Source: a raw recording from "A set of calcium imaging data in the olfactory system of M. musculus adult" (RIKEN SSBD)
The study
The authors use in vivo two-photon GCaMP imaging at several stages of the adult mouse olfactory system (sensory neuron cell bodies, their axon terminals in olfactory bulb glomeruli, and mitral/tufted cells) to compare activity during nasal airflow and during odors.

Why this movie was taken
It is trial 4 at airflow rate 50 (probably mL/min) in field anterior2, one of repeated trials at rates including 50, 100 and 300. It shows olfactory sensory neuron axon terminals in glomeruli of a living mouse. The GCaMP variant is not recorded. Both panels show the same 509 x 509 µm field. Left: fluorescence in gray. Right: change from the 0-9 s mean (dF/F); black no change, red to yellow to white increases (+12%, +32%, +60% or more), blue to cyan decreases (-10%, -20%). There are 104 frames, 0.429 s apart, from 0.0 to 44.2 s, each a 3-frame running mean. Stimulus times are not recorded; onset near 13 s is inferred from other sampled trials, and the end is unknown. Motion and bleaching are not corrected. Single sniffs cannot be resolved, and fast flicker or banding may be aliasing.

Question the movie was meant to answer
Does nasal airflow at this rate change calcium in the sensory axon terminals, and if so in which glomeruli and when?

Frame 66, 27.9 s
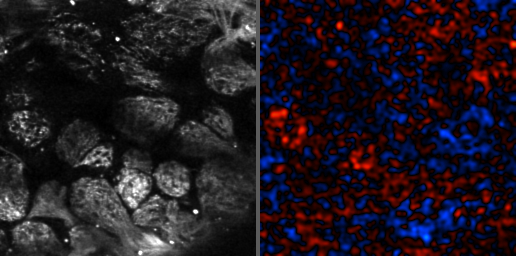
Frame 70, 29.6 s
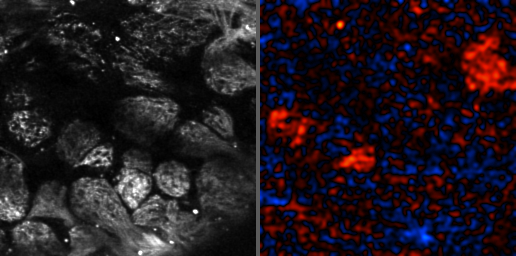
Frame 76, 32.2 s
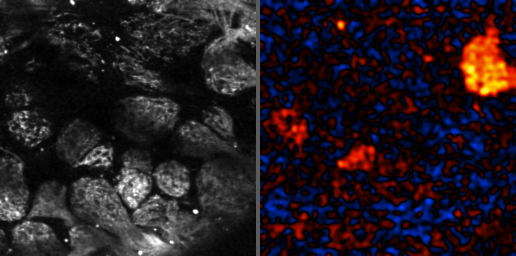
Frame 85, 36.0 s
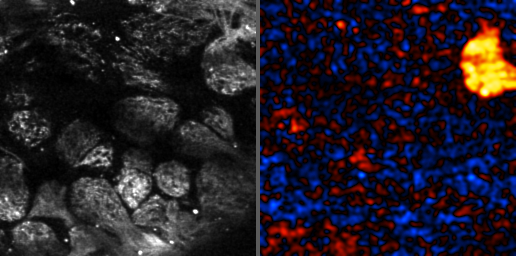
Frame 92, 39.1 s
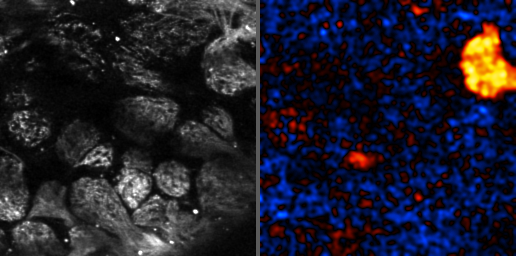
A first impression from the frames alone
Sensory axons of one glomerulus begin a slow, strong calcium rise only after airflow has probably ended. Frames: this glomerulus is flat or slightly negative during the probable airflow period. It turns weakly positive at about 27.5-28 s, climbs for about 8 s to roughly +30-34%, and is still near +21% at the end. Earlier notes report the same timing in all four rate-50 trials, a weaker rise at 100 and none at 300. A response that is largest for the weakest flow and starts after offset is the opposite of simple pressure or dose coding. Established: presynaptic inhibition and odorant transport in the nose can both shape terminal calcium. Inference: candidates are a true off-response, release from inhibition, late-arriving odorant cleared by stronger flow, or returning natural airflow. The slow multi-second climb fits accumulating odorant or sniff-by-sniff input better than a rebound.

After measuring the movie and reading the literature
One glomerulus brightens slowly after airflow apparently stops
In one mouse, the smell-nerve endings of one glomerulus out of 17 measured stayed quiet during nasal airflow and then slowly brightened for about ten seconds after the flow apparently stopped, in four of six trials (all three at the weakest flow, one of two at the middle flow, and not in the one strong-flow trial).

Flow times, breathing and no-flow trials are missing, so 'after airflow' and every cause below are inferences. One animal, one field.

The question was whether one set of sensory axon terminals in the mouse olfactory bulb becomes active only after nasal airflow has ended. The rise is real. It occurs in 1 of 17 glomeruli measured and in 4 of 6 trials: 3 of 3 at rate 50, 1 of 2 at rate 100, 0 of 1 at rate 300. In the main movie the large upper-right glomerulus sits 1-2% below its starting level during flow, leaves it at 27.5 s, reaches half its rise at 31.7 s and peaks at 36.9 s at +54% on the gray panel. The colour panel gives less because its detector offset remains. The whole glomerulus rises together, while its surround and the nerve above stay flat; drift is 0.1 pixel at most. Division by five neighbours leaves +45 to +52% at rate 50. The running mean blurs onset by under a second and could not produce this.

Other glomeruli provide a clock. One rises at 13.7 s in all six movies; declines and recoveries bracket the flow end at about 22-25 s, though one glomerulus in 50_2 fell fastest at 19.3 s.

Results against the first reading must be counted. In 100_1 the glomerulus began bright, fell 15% through flow and merely returned. The inverse relation to flow rests on six trials that may have been run in blocks, and neither order nor rate explains 100_1 being weaker than 100_3.

Half-rise is the same at 50 and 100, which speaks against delivery by flow volume. Release from inhibition fares poorly: the dip during flow does not predict the rise, and a more strongly dimmed neighbour recovers seconds sooner with a small overshoot. I favour an odorant reaching one receptor type when ordinary air exchange returns (about 45%), over an off-response or pressure response (about 20%) and a spontaneous or breathing-state change (about 15%). The rate-300 absence fits none of these simply. Varied flow duration, filtered air and interleaved rates would decide.

Post-stimulus responses are known. Lateral-bulb sensory terminals respond after weak-odor trials when a vacuum returns, traced to pressure with clean air, but not in the dorsal bulb (PMC6768483). Mixed-cell signals can peak long after odor offset (PMC6397951). What may be new is the seconds-long climb in one terminal field after plain airflow. The probable source paper could not be read and may already plot it.

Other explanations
1. True off-response or pressure-change response of the sensory neurons (about 20%). For: similar onset at 50 (25.7, 25.7, 27.5 s) and 100 (27.0, 26.6 s), and a sensory-terminal precedent (PMC6768483). Against: slow climb; absent in 1 of 1 trial at rate 300, where the pressure step should be largest. The decisive test, varied flow duration, is not in the data: a fixed delay from flow start is not excluded. 2. Bolus whose transit depends on flow volume (about 5%). Against: it should come about twice as early at 100; half-rise is 30.5-31.3 s at 100 and 30.9-31.7 s at 50. 3. Release from presynaptic inhibition (about 8%). For: small dip during flow. Against: dip does not predict rise across 6 trials (r = 0.24; the deepest dip, 100_1, has no rise above baseline); a more strongly dimmed glomerulus recovers 3-6 s sooner and overshoots by only 5-17% at rate 50. 4. Spontaneous, arousal or breathing change (about 15%). For: the target varies by itself before flow in 100_1 and 100_3; the latter bump is partly field-wide. Against: common timing in the four rising trials and confinement to one glomerulus. 5. Motion, focus or display artefact (under 3%).
Rate versus order: resting brightness of another glomerulus rises 0.183, 0.205, 0.221, 0.232, 0.236, 0.250 in 50_1, 50_2, 50_4, 100_1, 100_3, 300_4, suggesting blocked rates. Against a simple series: 300_4 resembles 100_1 (0.952) more than 100_3 (0.946), and the target's rise is not monotone (50_4 strong, 100_1 none, 100_3 intermediate). Order is neither shown nor excluded as a cause.

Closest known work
Nearest: PMC6768483 (opened), sensory-terminal calcium imaging in mouse dorsal and lateral bulb. Same: some glomeruli respond after stimulation ends, mostly in weak-odor trials (50.6% of 149 lateral glomeruli larger at removal than onset at 0.1% odor; 9.6% at 1%), and clean-air tests tie this to a pressure change when the vacuum returns. Differs: lateral bulb, not seen dorsally; breathing responses at vacuum onset within 12-s trials, no slow climb described in the passages read. PMC6397951 (opened): slow-rising glomerular signals peaking long after odor offset; odor stimuli and mixed cell types. PMC3578271 (opened): OFF responses in 3% of responding juxtaglomerular cells and 2% of glomerular regions, tied to offset in the OFF cells by varying duration; mixed neuropil dye, circuit origin argued. PMC12506969 (opened): airflow discrimination; summarises that stronger nasal flow increases amplitudes in several glomeruli. PMC7335155 (opened): receptor antagonism; no offset rise in passages read. PMC13116878 (opened in part): airflow contributes to basal glomerular activity. PMC6596515 and PMC7443284 unavailable. Left as possibly new: a slow rise, seconds long, in one sensory-terminal glomerulus after plain nasal airflow.

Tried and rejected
Motion, focus and saturation. Field-wide brightness change: neighbour-corrected rise remains. Spread from nerve or surround. Smoothing as source of the early onset: unsmoothed onsets similar at rate 50; in 100_1 the onset shifts from 27.0 to 30.9 s, so its timing is unreliable. Volume-scaled transport. Flow dip predicting the rise (r = 0.24). Some single 16-px boxes also rise 27-41% relative to the flow period in the low-rate movies, probably from recovery of dimmed regions. A folder other4 that I had not opened through the tool was not used.

